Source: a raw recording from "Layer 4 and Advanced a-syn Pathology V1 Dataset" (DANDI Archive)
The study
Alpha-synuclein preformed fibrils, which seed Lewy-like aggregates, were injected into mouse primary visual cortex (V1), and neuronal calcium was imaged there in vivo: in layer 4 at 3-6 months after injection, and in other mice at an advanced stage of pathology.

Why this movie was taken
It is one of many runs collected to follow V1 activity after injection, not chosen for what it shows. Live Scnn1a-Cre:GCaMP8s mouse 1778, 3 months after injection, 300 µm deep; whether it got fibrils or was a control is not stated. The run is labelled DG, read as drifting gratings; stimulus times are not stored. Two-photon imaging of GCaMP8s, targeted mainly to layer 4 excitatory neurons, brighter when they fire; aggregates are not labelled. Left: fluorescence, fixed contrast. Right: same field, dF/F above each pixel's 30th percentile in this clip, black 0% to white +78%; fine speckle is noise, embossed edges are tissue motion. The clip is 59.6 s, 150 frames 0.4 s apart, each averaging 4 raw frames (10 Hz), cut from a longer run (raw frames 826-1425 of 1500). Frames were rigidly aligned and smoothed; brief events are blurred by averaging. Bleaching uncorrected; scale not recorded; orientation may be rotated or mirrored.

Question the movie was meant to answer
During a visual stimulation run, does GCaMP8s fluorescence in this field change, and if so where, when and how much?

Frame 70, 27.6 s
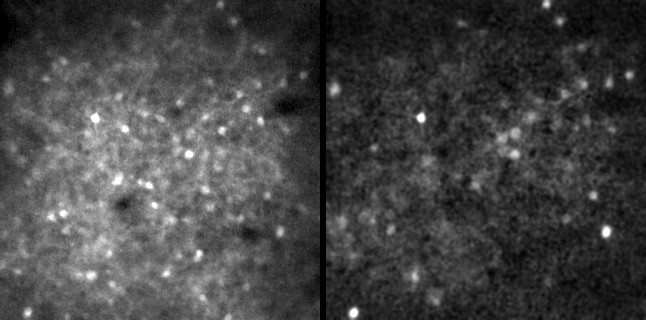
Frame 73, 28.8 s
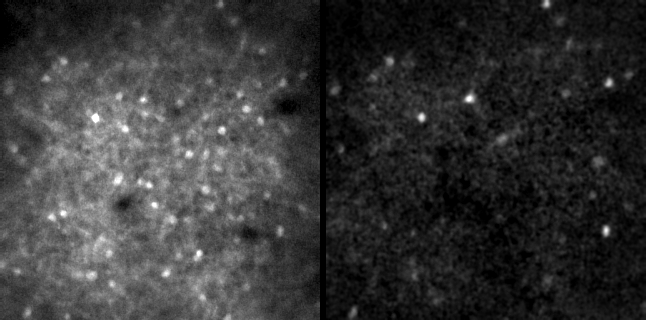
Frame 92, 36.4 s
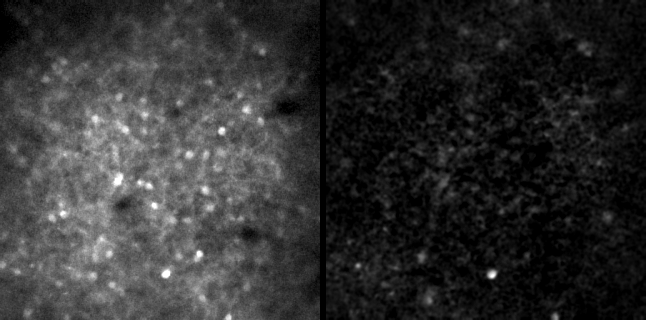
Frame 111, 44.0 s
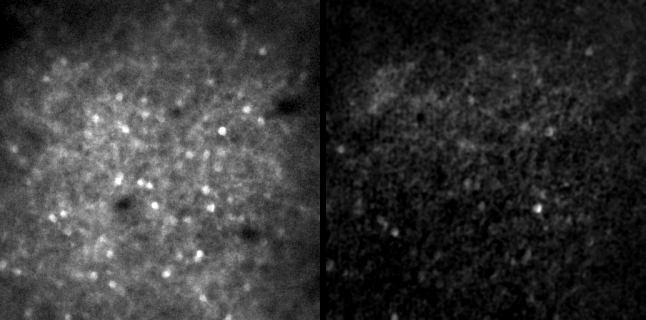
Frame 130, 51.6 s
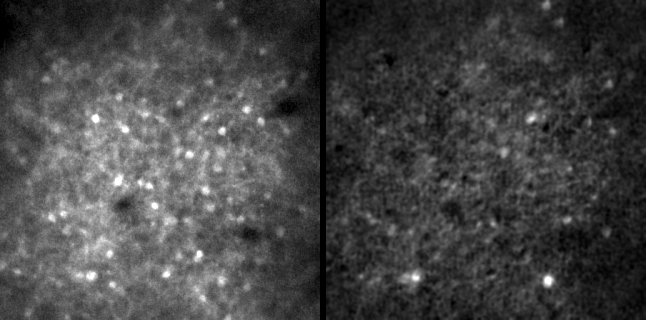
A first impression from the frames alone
The same neurons return in roughly the same order: cluster leader, its neighbours, then the vessel-side pair. Seen: at 23.6-24 s one mid-field soma leads, two close neighbours brighten by 27.2-27.6 s, a vessel-side soma lights at 27.2 s and its immediate neighbour is strong at 30.0-30.4 s. From 54 s the same leader is bright first (54-56 s), the two neighbours jump at 57.2 s, the same vessel-side soma flares from 58.0 s and its neighbour builds to 59.6 s. The notes missed that the vessel-side soma was already active at 27.2 s. The lateral-edge, lower-corner and one upper cell join both times. Inference: an ordered ensemble recurs, either because a stimulus sequence repeats or because recurrent circuitry replays it. The second pass looks faster, and the upper cell that dominated the first is weak in the second, so the repeat is partial.

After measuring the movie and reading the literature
Visual neurons re-fire together; order not proven
In one movie of a mouse's visual cortex, 44 of 127 active sites lit up in both of two episodes about half a minute apart, but whether they did so in the same order, and whether the cause was the visual stimulus, the animal's state or a small shift of the imaged depth, could not be settled.

The claim is that the same visual-cortex neurons return in roughly the same order. The tests that this needs are order against shuffled timing, alignment to the stimulus, freedom from depth change, and more recurrences. The first is borderline. The second can only be approximated, because stimulus times are missing, and came out at chance. The third cannot be completed without a depth reference. The fourth needs the full run, of which this clip is 60 of 150 s.

What is seen: all eight named cells brighten in both episodes, largely at the stated times. Of 127 active sites, 44 join both, against 30 under shifted timing. That excess shrinks to 24 against 18 (p=0.065) after global and motion terms are removed, and disappears after off-cell texture is removed.

Order is not established. Timing across the 44 shared sites correlates at 0.59, but the null averages 0.33 and p is about 0.06. Onset rank is within its null. The named cells give 0.70, p=0.054, but they were selected by eye. Several of them fire again at 36-41 s in another order.

A broader repeat covers three successive states from 15 s and from 39 s and includes sites nobody named. Its best-ordered windows beat all 200 null maxima, yet the statistic also comes out high when arbitrary shared signals are mixed in, and falls to p=0.085 after texture removal. Texture away from detected cells follows the same course, r=0.80. This could be depth drift or real neuropil activity; the rolled-component control gave mixed results.

A 4-s whole-field rhythm is present here and near 4 s in four of five other movies. It probably reflects gratings, although a field-wide gain or focus change is not excluded. Only 8 of 16 named onsets fall near its ticks, as chance predicts, so stimulus driving of this group is an inference.

Processing: averaging four frames limits timing to 0.4 s and could blur the order of close onsets, but not create delays of several seconds. The right panel's baseline and clipping distort peaks, so most tests used the left panel. The second episode is cut off by the end of the clip, which biases late onsets. No depth correction was made.

The best-order test was within its null in four other movies and not testable in one. The nearest paper opened, PMC8376248, already reports recurring V1 ensembles and persisting sequences. I judge this most likely a recurrence of co-active, probably co-tuned cells (45%), with depth drift and arousal as live rivals. Whether this mouse received fibrils is unknown, so it says nothing about pathology.

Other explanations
1. Slow depth shift or brain movement shaping which cells are seen: about 25%. For: off-cell texture has the same similarity structure as the cells (r=0.80); removing its first three components takes the block matches from 0.34-0.52 to at most 0.17, and two turn negative. Against, and important: the control is not clean. Removing the same components rolled in time also abolished the matches in 1 of 3 trials, spared most in 1 and gave a mixed result in 1. Off-cell pixels contain dendrites and faint cells. Lateral shifts are at most 0.5 px and named transients are fast and large. Testing needs a depth stack; not available.
2. Arousal or locomotion: about 17%. Neuropil is raised in both episodes. Behaviour not stored; untested.
3. Recurrent replay of an ordered ensemble: about 5%. Loosely similar order is the only support; no grey-screen period can be identified.
4. Chance coincidence of slow, broad transients: about 5% for membership, much more for order, where p is about 0.06.
5. Whole-field gain change, light or display effect: about 3% for the two episodes, but open for the 4-s dips. Relative change is about 0.6-1.3 everywhere sampled, including the vessels, so a multiplicative gain or focus change is not excluded; a uniform added light is, because absolute change in neuropil is 9-15 times that in the corner and largest vessel (only 2.4-4 times that in two other vessels). Sharpness falls as brightness rises (r=-0.83).

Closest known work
NEAREST, opened at passages: PMC8376248. Mouse V1 layer 2/3, ensembles in spontaneous activity and under repeated drifting gratings; temporal sequences in windows of about 1 s, found with seqNMF, persist across days. Same: recurring V1 ensembles, with order, in calcium imaging. Different: layer 2/3, one direction, known stimulus times, weeks, no fibril study. Left as new here: only the layer 4-targeted line and a slower, several-second scale, with order unproven, so nothing established.
PMC7092962 (opened at passages): about 90% of layer 4 cells respond to drifting gratings; 300 um is near the layer 3/4 border. No sequences in the passages read.
PMC4338011 (opened at passages): V1 populations under 8-direction gratings of about 3 s, 8 repeats, awake and anaesthetised; no order analysis in the passages read.
PMC7318612 (opened at passages): axial motion of several microns in awake mouse V1 alters apparent activity, shown for synapses rather than somata.
PMC8643497 (not opened, start of abstract only): cortical circuits after striatal alpha-synuclein seeding.

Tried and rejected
Onsets of named cells on the 4-s clock: 8 of 16, chance level; my earlier statement that the leader switches on near ticks rested on selected events (5 of 7 in full) and is withdrawn. Fixed 16-s or 32-s repeat: not supported; 24 s nominal p=0.018, uncorrected. Common lag across movies: lags differ, after detrending that may itself create them. Four-second comb in pattern similarity: best period 4.0 s in all six movies but not above the shift null, which keeps each cell's own rhythm, so undecided. Best-order statistic: with rolled regressors, which mix an arbitrary shared signal into the traces, it still gave rho 0.82-0.93 at p 0-0.015 and different windows; after true texture removal p=0.085. It therefore does not establish a sequence. Symmetric brighter/dimmer sites (257/239 against shifted medians of about 80): counts under some shifted labels approach this (up to 250/229), and many dimmer sites are flat cells under rising neuropil, so not proof of drift. A check failed on formatting and was rerun as a check.

